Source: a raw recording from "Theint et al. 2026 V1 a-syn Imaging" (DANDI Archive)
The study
Lewy body dementias involve alpha-synuclein aggregates in cortical neurons and impaired visual perception. The authors inject primary visual cortex (V1) of Thy1-jRGECO1a mice with alpha-synuclein pre-formed fibrils, which seed aggregates, or a control solution, and image the awake mice through a cranial window over the following months.

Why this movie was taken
It is one of many recordings of spontaneous or grating-evoked activity, made to compare neuronal activity between treatments and over time; it was not chosen for what it shows. Mouse 284, awake and head-fixed before a black screen, 7 months after injection; the file does not say which injection it received. Upper layers of V1, depth not given. jRGECO1a brightens in neurons and their processes when they fire; it does not report aggregates. Left: fluorescence. Right: same field, dF/F above each pixel's 30th percentile in the clip, 0% (black) to +75% (white); faint flickering grain is photon noise. 150 frames, 0.4 s apart (four 10 Hz raw frames averaged), 0-59.6 s, excerpted from a 3000-frame recording. Pixels 1.1 µm. Frames rigidly aligned; motion in depth remains. No stimulus is recorded. Fast events are blurred by averaging.

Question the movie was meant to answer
Which cells or processes, if any, change in brightness without a visual stimulus, where, when, how often, and separately or together?

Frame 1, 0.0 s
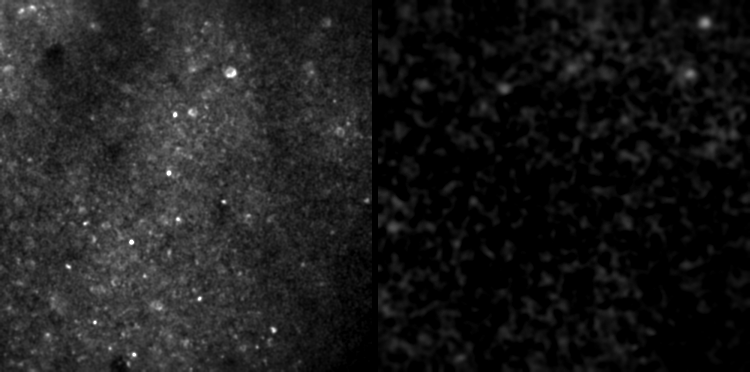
In this patch of upper-layer V1 in an awake mouse, excitatory neurons, mainly pyramidal cells under the Thy1 promoter, express jRGECO1a. Spikes open voltage-gated calcium channels, calcium binds the sensor, and it brightens within tens of milliseconds. Once spiking stops it dims fast: half-decay times of about 110-180 ms were measured in V1 of Thy1-jRGECO1a lines under anaesthesia [PMC6181368], so a brief burst should span only one to three of these 0.4 s frames. Dendrites and axons too thin to resolve form the mottled neuropil haze; a few rounded, soma-sized profiles stand out in it, and the darker gaps are probably blood vessels or their shadows. The sharp puncta are probably sensor accumulated in lysosomes, which jRGECO1a is known to do in cortex [PMC4846379], or autofluorescent lipofuscin; they are not evidence of alpha-synuclein aggregates, which this sensor does not report.

With no stimulus recorded, any firing would come from recurrent cortical input, thalamic drive or behavioural state. The recording asks which neurons fire this way, and whether alone or together.

At the start the network is mostly quiet: dF/F is near baseline, including in the close-up, where only weak grain and a faint spot at one edge appear. Two small compact spots are modestly raised elsewhere, possibly neurons or processes with recent activity, but one frame cannot show whether they are rising or decaying. High baseline fluorescence alone does not mean firing.

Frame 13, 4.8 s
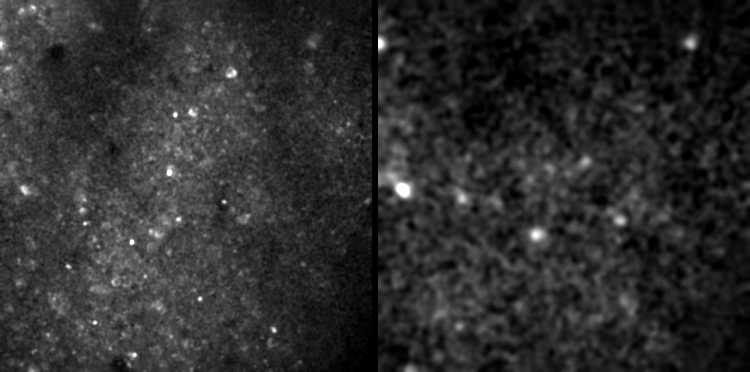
Small sets of neurons now fire briefly and sparsely without a recorded stimulus, and the active set keeps changing. Two nearby soma-sized profiles in the lower field brighten together at 1.6 s and have nearly faded by 2.4 s, when the field is close to baseline. The lower of the two fires again, alone, at 2.8 s, so their pairing is loose. Another cell flashes at 3.2 s, and others follow at 4.0 and 4.8 s. Such short transients fit spike bursts followed by calcium clearance, although active dendrites cut in cross-section could look similar.

Some cells repeat: one near the centre brightens modestly at 0.8 s, falls back, then fires more strongly at 4.0 s and stays raised now. The strongest current response is in a left-side neuron close to, but distinct from, one active around 2.0 and 4.0 s, and an upper-left-edge cell fires strongly in the same frame.

The neuropil also brightens now, mainly through the middle and lower tissue, probably from shared axonal and dendritic activity; in mouse V1 such neuropil signals are coherent over at least 200 µm [PMC5519560]. The sharp puncta keep their own brightness meanwhile, so a change of focus or laser power is unlikely to explain the rise. They and the brightest ring-shaped cell show little dF/F, so their brightness mostly does not report firing.

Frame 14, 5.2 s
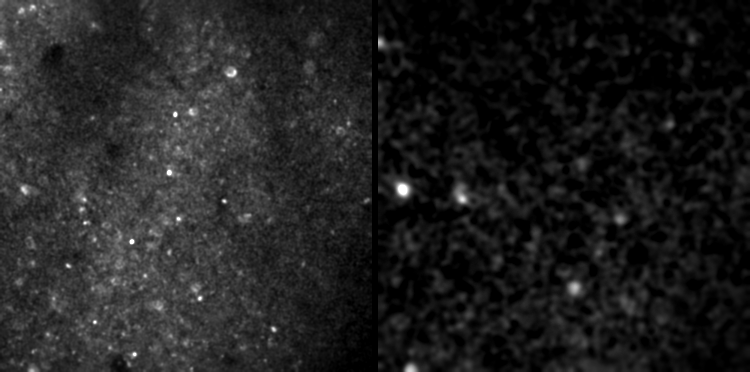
The active set turns over again while the shared neuropil signal collapses: dendritic and axonal haze that was raised through the middle and lower tissue falls to less than half within 0.4 s. The left-side neuron stays strongly bright, so it is probably still spiking. Its neighbour toward the centre stands out more clearly, now as a compact spot with a dimmer extension, perhaps a soma with a proximal dendrite or two adjacent profiles. A soma-sized profile below the centre switches on, and another at the lower edge strengthens. The cell near the centre that was clearly raised drops to background, and the upper-right cell nearly fades.

The widespread loss within one frame is what jRGECO1a should show when spiking stops, because 0.4 s is two to four of its half-decay times in V1 of Thy1 lines [PMC6181368]. The sharp puncta neither dim nor blur as the haze falls, so refocusing is not needed to explain it. A brief shared volley has probably ended, and the opposite changes in individual cells show that each neuron keeps its own firing time.

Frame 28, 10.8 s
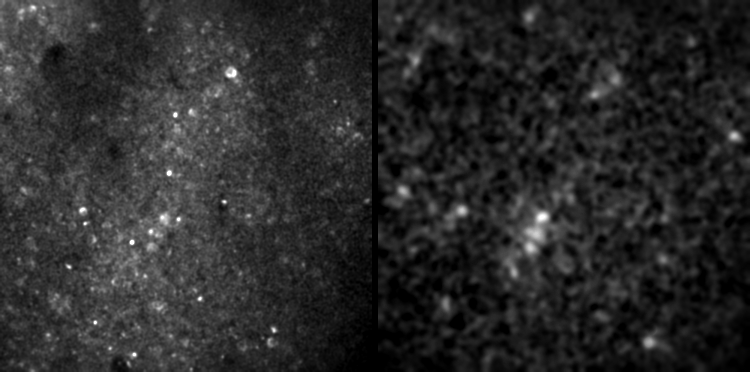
Firing moves from isolated neurons to a local group. The left-side neuron holds near the display ceiling until 6.4 s and is faint by 7.2 s; a plateau of about 1.6 s far outlasts the sensor's decay, so it probably kept spiking. At 6.4 s two lower-edge cells fire strongly together. Two widely separated soma-sized profiles, one left of centre and one at upper right, then begin to brighten at 7.2 s and are much brighter at 8.0 s. The left one, the strongest response there, is still at the ceiling at 8.4 s, is lower by 8.8 s and is gone by 10.0 s, while the upper-right one is gone by 8.8 s. At 8.4 s one of the earlier lower-edge cells fires again with a third lower-edge neighbour. Such pairings could be chance.

At 9.6 s the field is almost silent, and at 10.0 s a small profile beside the brightest ring-shaped cell fires strongly with little else active. By 10.8 s several adjacent profiles below the centre light up together amid raised neuropil, and the left-side neuron and a profile toward the centre are modestly active again. The cluster resolves into separate rounded spots in raw fluorescence, so it is probably a group of neighbouring neurons sharing excitatory input. The sharp puncta stay steady through the field-wide dip and rebound, which are therefore probably changes in activity.

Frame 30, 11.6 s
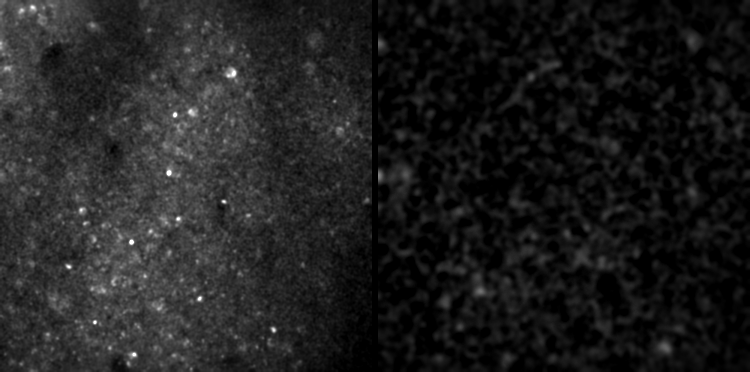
The local group goes dark within 0.8 s, and its members do not fade in step. The brightest profile, at the top of the cluster, drops to background by 11.2 s, while two profiles just below it and a left-side profile nearer the centre stay moderately raised. All are near baseline by 11.6 s, as is most of the neuropil. The unequal fading fits separate neurons or processes whose bursts ended at different times.

Calcium clearance can account for the speed, since the sensor loses most of its signal within two frames once spiking stops. A soma-sized profile at the lower right that was raised at 10.8 s also sinks out of the raw fluorescence, while the sharp punctum beside it is unchanged; this neuron is dim at rest and shows itself mainly when it fires. A faint thin line in the upper field at 11.6 s may be an active dendrite, but it lasts a single frame and is little stronger than the photon noise, so it may be chance.

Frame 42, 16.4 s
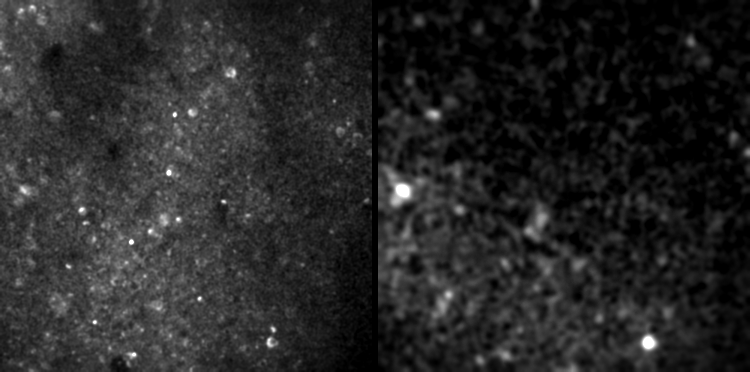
Spontaneous firing rebuilds after a near-silent spell, first as scattered activity, then as two group events. From 12.8 to 13.6 s, single profiles brighten and fade in changing places: one near the brightest ring-shaped cell, then the upper-right cell and several in the lower field. At 14.4 s a broader event follows, with raised neuropil, two strongly firing lower-field cells and several more modest ones elsewhere. It has largely faded by 15.2 s, and at 16.0 s an upper-field cell fires nearly alone.

At 16.4 s, two widely separated neurons reach or exceed the 75% ceiling, having been near baseline at 15.6 s, as a burst of spikes would produce. One, at lower right, now shows a ring, consistent with a soma whose nucleus excludes the sensor. The other is the same left-side neuron that fired from 4.8 to 6.4 s, and has short extensions, probably proximal dendrites. A central profile, modestly raised at 14.8 s, brightens again.

Neuropil rises mainly in the lower left, so the two neurons may share recurrent or state-related drive, though one coincidence proves little. A left-side profile that dimmed at 12.4 s has brightened again by 15.6 s while the sharp puncta stayed steady, so its slow swing is more likely activity than refocusing.

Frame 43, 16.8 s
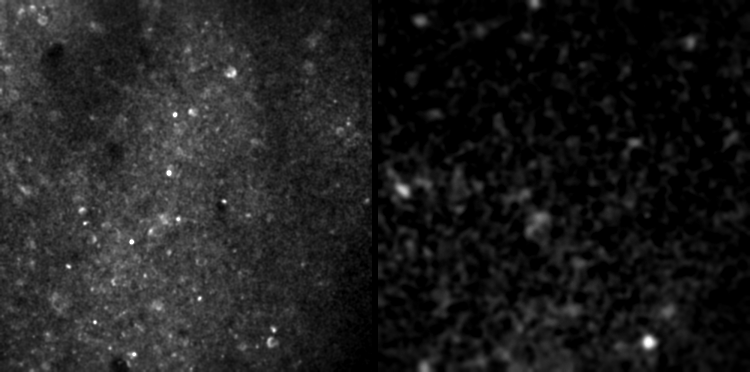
The two strongly firing neurons part ways. The left-side cell drops from the display ceiling to a clearly lower but still high level, as expected if its burst has ended and calcium is being cleared. The lower-right cell stays close to the ceiling, so it probably fired longer or later. Their shared onset therefore did not lead to matched activity. The left-side cell's extensions lose most of their signal while its soma stays bright, as thin dendrites generally clear calcium faster than somata.

The lower-left neuropil falls back by about half, and profiles at upper left and lower left drop to background within 0.4 s. The sharp puncta hold their brightness through both frames, so this is again the fast fading expected of the sensor when a shared volley ends. The central pair of profiles now forms a dim, partial ring, perhaps one soma around its nucleus rather than two cells. A few weak spots appear or strengthen near the upper and lower edges.

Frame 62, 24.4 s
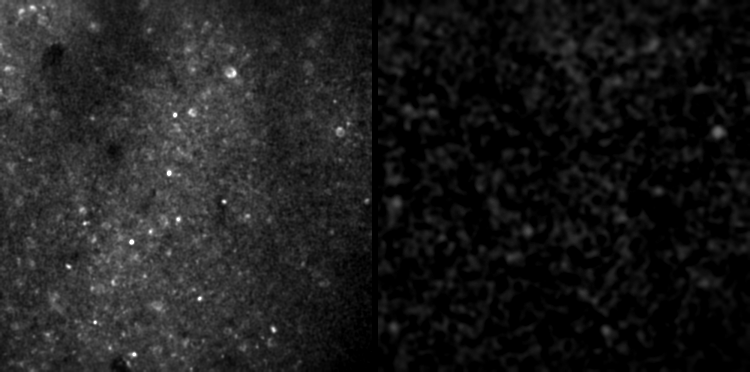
The network falls back to sparse firing after the two strong bursts, then two left-side neurons fire strongly. The left-side cell is near baseline by 17.2 s. The lower-right soma dips at 17.2 s, rises slightly at 17.6 s, as if it fired again, and is gone from the raw fluorescence at 18.0 s while the sharp punctum beside it persists, so ended firing and calcium clearance explain its loss. The upper-right cell also peaks at 17.6 s. Central activity outlasts the lower-right soma, passing to an adjacent ringed profile at 17.6 s, and is gone by 19.2 s.

The upper-right cell and an upper-left-edge profile are moderately raised together at 18.0 s but not at 19.2 s, and only weak profiles follow. After near silence across most tissue at 22.0 s, neuropil rises mainly in the lower half from 23.2 s. At 23.6 s two neurons on the left fire together to near the display ceiling: one in the upper left, and one beside the earlier burst cell, the same neighbour that fired near 2.0 and 4.0 s. The upper one is much weaker by 24.0 s, while the lower one holds and then drops.

Now the field is quiet again, with a right-side soma around a dark nucleus modestly raised, as it was at 22.4 s.

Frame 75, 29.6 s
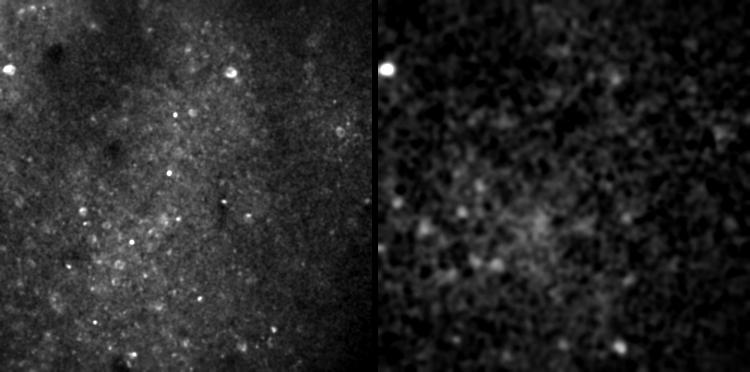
The network goes from sparse, alternating firing to its broadest event since 16.4 s. After near silence at 24.8 and 26.0 s, an upper-left-edge cell bursts to near the display ceiling at 26.8 s while a lower-right profile, a soma apart from the nearby steady punctum, also brightens. Both are off by 27.6 s. The edge cell fires again, less strongly, at 28.4 s, and the lower-right soma returns more strongly at 28.8 s. The punctum between them and other cells does not change, so these look like true separate bursts. A left-side cell brightens at 28.0 s and a ringed central profile peaks at 28.4 s; both have largely faded by 28.8 s.

By 29.6 s the upper-left-edge cell exceeds the display ceiling, its third burst in about three seconds and its strongest, and becomes one of the brightest cells in raw fluorescence. Several lower-left profiles and the surrounding neuropil rise with it, probably through shared recurrent or state-related drive. The lower-right soma is off again, while a different one nearby is on.

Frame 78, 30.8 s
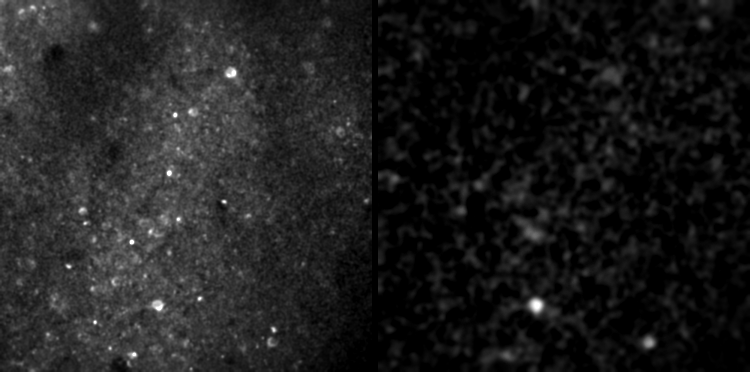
The broad event breaks up into staggered firing by individual neurons. The left-edge cell falls from the display ceiling to about half at 30.0 s and to background by 30.4 s, the pace expected when spiking stops. At 30.0 s several lower-left profiles are raised together, then most drop out. One left of centre instead peaks at 30.4 s, along with a right-side profile, and both have largely faded by 30.8 s.

A soma in the lower field, the one active at 1.6 s, is weakly raised at 30.0 and 30.4 s and is now the strongest response, bright in raw fluorescence too. A weak start followed by a jump suggests a few spikes and then a stronger burst. At lower right, the profile active at 29.6 s is off by 30.4 s. The ringed soma below the steady punctum, which burst at 16.4 s, switches on at 30.0 s and stays on; it is a different cell from the one that fired at 26.8 and 28.8 s. The neuropil subsides to a weak central patch, so these two neurons are probably firing beyond the shared drive.

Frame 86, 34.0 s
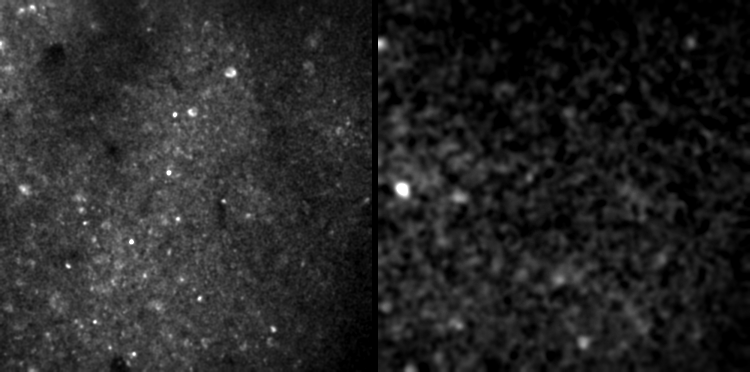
The active set moves from the lower to the upper field, then two left-edge neurons fire strongly together. The lower-field soma drops from near the display ceiling to faint by 31.2 s, and the lower-right cell is off, losses that calcium clearance can produce in one frame when spiking stops. With the lower field nearly silent, widely spaced profiles at the top, upper right and upper left edge brighten together by 32.4 s and mostly fade by 33.2 s; the soma beside an upper-central punctum stays raised longer. Two elongated profiles near the centre brighten only at 32.8 s.

At 34.0 s the left-side neuron that fired at 4.8 and 16.4 s jumps from background past the ceiling and brightens in raw fluorescence, most likely a spike burst. A cell at the upper left edge, which also fired with it at 4.8 s, rises in the same frame, about 160 µm away. A neighbour and the lower-left neuropil rise modestly. Repeated joint onsets hint that these two neurons receive common input. The sharp puncta hold steady, so the alternation between upper and lower field is more likely a change in which neurons are active than a tilt in focus.

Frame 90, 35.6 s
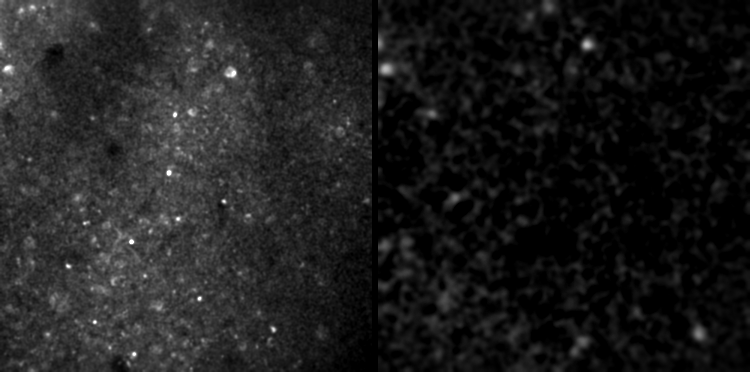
The activity runs through the lower-field neurons as a staggered sequence. The left-side cell fades stepwise from above the display ceiling at 34.0 s to background by 35.6 s, as does its upper-left-edge partner more weakly. This decay is slower than the sensor's own clearance, so both probably kept spiking at a falling rate.

At 34.4 s a string of separate profiles brightens and one at the lower edge reaches the ceiling. One drops out by 34.8 s, while the next holds and shows a nucleus-sparing ring in raw fluorescence, so it is probably a soma. Another ringed profile switches on nearby and peaks at 35.2 s, after most of the others have gone, as the upper-right cell rises to its own peak at 34.8 s and fades. Shared neuropil activity probably set the window, with each neuron bursting at its own time.

The neuropil has fallen by half at 35.2 s, and by 35.6 s the main responses are scattered: an upper-left-edge cell that rises over two frames, an upper-central profile and a lower-right one.

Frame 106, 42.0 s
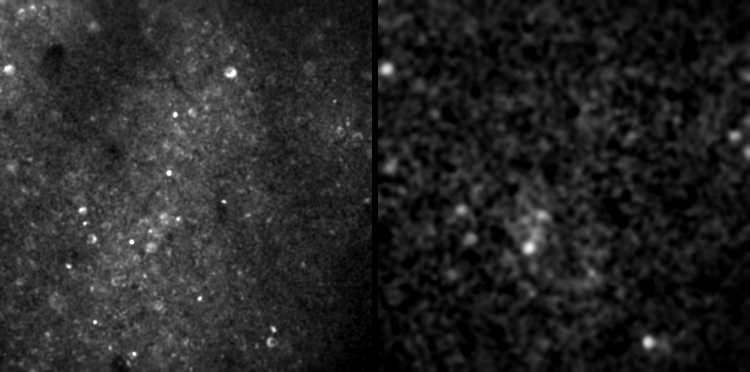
Individual neurons fire out of step, then several become active together. One near the centre brightens at 36.8 s, as neuropil rises, and is off by 37.2 s, when the left-side neuron bursts again to the display ceiling without its upper-left-edge partner. By 37.6 s the field is nearly silent. At 38.8 s a soma in the central cluster, active in the 10.8 s group, exceeds the ceiling while the lower field's neuropil is near baseline, most likely an isolated spike burst. It drops by more than half in one frame but lingers weakly to 40.8 s, so occasional spikes probably follow, then brightens again at 42.0 s. At 41.2-41.6 s the upper-left-edge partner fires, with the left-side neuron only weakly raised. At the right, one cell peaks at 40.4 s and its immediate neighbour from 40.8 to 42.0 s.

At 42.0 s the repeating cluster soma is joined by profiles just above it, two left-side cells, the other upper-left-edge cell that burst at 29.6 s, and a nucleus-sparing soma below the lower-right punctum, the 16.4 s burst cell. The central cluster with the left pair resembles the 10.8 s group, hinting at shared input. Neuropil rises too, while the sharp puncta stay steady, so the grouping probably reflects activity.

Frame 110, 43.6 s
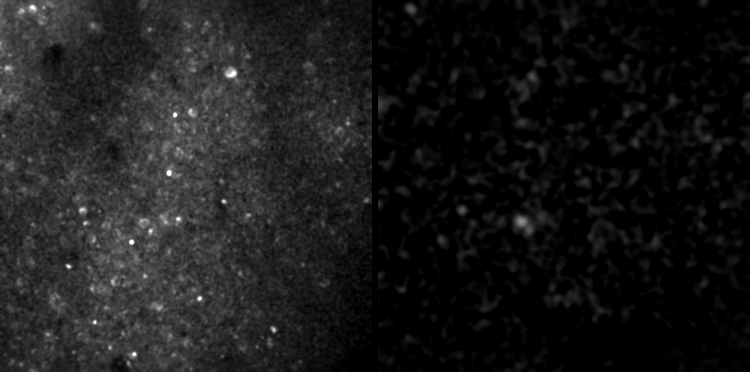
The grouped activity breaks up, and firing persists longest in the central cluster. By 42.4 s the neuropil has halved and the upper-left-edge and right-edge cells are off, yet the repeating cluster soma climbs to the display ceiling and an immediate neighbour above it brightens. These two therefore probably kept spiking after the shared drive ended. The soma keeps about a third of its signal at 42.8 s and is at background by 43.2 s, the course expected of calcium clearance after a burst. The upper cell of the left pair dims more gradually to a faint spot, so it probably still fires a little.

Two upper-central profiles brighten modestly at 42.8 s and fade. With the field otherwise almost silent at 43.6 s, a different profile in the cluster, above and beside the earlier soma, becomes the main response. It has a rounded, ring-like outline in raw fluorescence and lies where a ringed profile peaked at 35.2 s, so it is probably that soma taking another turn. The lower-right ring has vanished beside its unchanged punctum, as a neuron dim at rest does when it stops firing.

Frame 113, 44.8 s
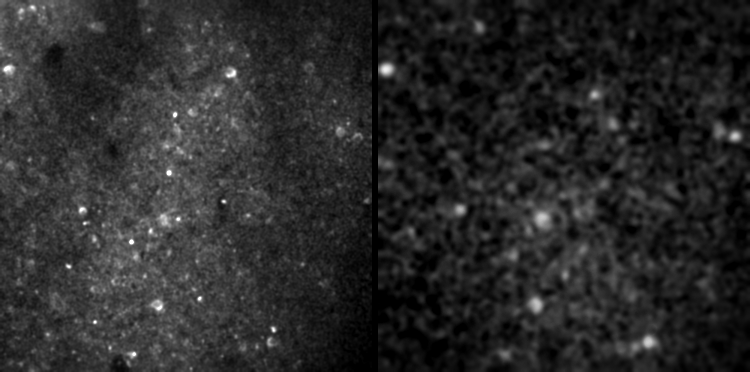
The network re-forms a broad active group after another lull, with its members joining at different times. The cluster soma active at 43.6 s is at background by 44.0 s, when only weak, scattered spots remain. At 44.4 s the upper-left-edge neuron that burst at 29.6 s jumps past the display ceiling and brightens strongly in raw fluorescence, most likely a spike burst. With it rise a left-edge soma below it, weak again by 44.8 s, two adjacent right-side cells, and the upper member of the central cluster, which stays raised. The two right-side cells are now active together, the lead passing from one to the other.

By 44.8 s the left-edge burst is waning as the neuropil rises further. The lower-field soma that fired at 1.6 and 30.8 s, the upper cell of the left pair and the ringed lower-right soma join in. Many of these resemble the 42.0 s participants, suggesting recurring shared drive. The sharp puncta do not change between lull and event, so a returning focal plane is unlikely to produce the resemblance.

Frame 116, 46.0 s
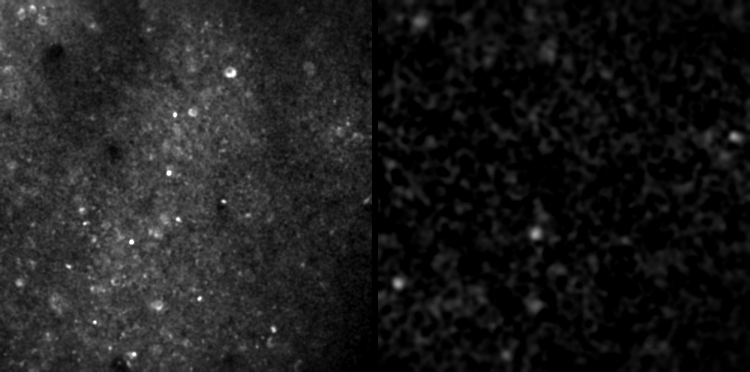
The broad event resolves into bursts at different times, then nearly silences. At 45.2 s the upper-left-edge neuron is off and the upper cluster profile has faded, while the lower-field soma and the ringed lower-right soma climb to the display ceiling. The lower-field soma holds there through 45.6 s, so it probably kept spiking, but the lower-right cell has already dropped to about half.

Also at 45.6 s, a distinct cluster member just below the earlier profile, the central cell that fired at 4.0-4.8 s, jumps from background past the ceiling, most likely a fresh burst. An upper-central profile, a right-side cell and two adjacent left-edge profiles, one of them the repeating left-side neuron, join it. Shared drive may open the window, but these cells do not fire in step.

By 46.0 s the neuropil has collapsed and the lower-field soma is barely raised, as fast clearance after the end of spiking would produce; the sharp puncta are unchanged. The new cluster burst remains moderate, and a lower left-edge soma, weakly raised at 45.6 s, now stands out, so some activity outlasts the shared signal.

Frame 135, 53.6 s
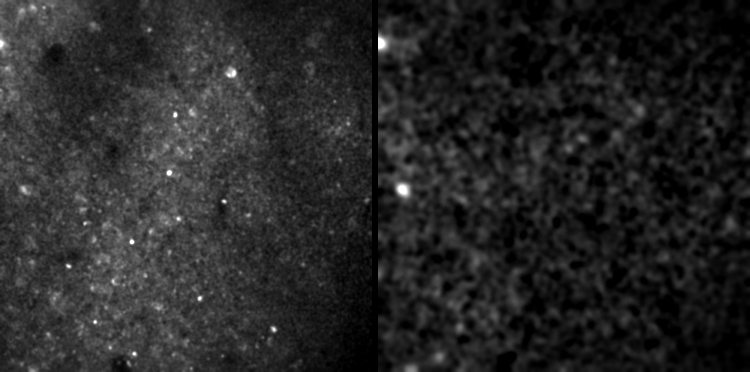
Activity declines, with sparse bursts in changing places, then returns mainly on the left. At 46.8 s a lower-left cell fires alone. At 47.6 s two adjacent upper-central cells fire together; the one beside the upper-central punctum stays raised to 48.8 s and is bright in raw fluorescence, so it probably keeps spiking. At 48.8 s the upper-right cell fires strongly, and by 49.2-49.6 s the field is almost silent.

At 50.8 s the repeating left-side neuron and a lower-right cell burst together to near the display ceiling, with raised lower-left neuropil. By 51.2 s only the lower-right cell remains, fading. At 52.4-52.8 s neuropil rises, most clearly at upper left, with several scattered profiles on the left, probably reflecting shared local input.

By 53.6 s those profiles have faded, while the upper-left-edge neuron and the left-side neuron farther down, neither clearly raised at 52.4 s, exceed the display ceiling and stand out in raw fluorescence. Strong spike bursts are the likeliest cause. This is the same pair that started together at 4.8 and 34.0 s, so common input becomes more likely. Neuropil is now more diffuse.

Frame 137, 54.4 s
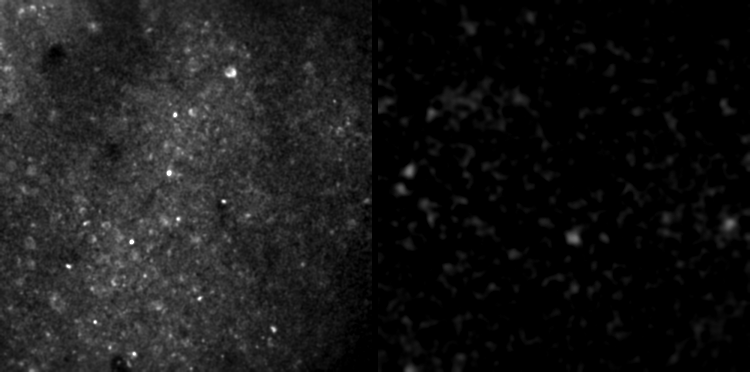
The two left-side neurons end their activity at different times, and firing passes to other cells as the shared signal subsides. By 54.0 s the upper-left-edge neuron has lost about half its signal or more, but the one farther down is still near the display ceiling, so it probably fired longer or later. In that same frame a soma-sized profile below the centre, some 40 µm to the side of the recurring cluster and not active before, jumps from background to near the ceiling and brightens in raw fluorescence, most likely a fresh spike burst. A right-side cell, faint at 53.6 s, rises more modestly with it.

By 54.4 s both are dimmer but still visible, consistent with calcium clearance, and the left-side neuron is weak. Its immediate neighbour just above, raised at a similar low level since 53.6 s, is now slightly the stronger of the two. Neuropil falls in two steps to near baseline, about the pace at which the sensor clears, while the sharp puncta hold their brightness. The shared drive has probably simply ended.

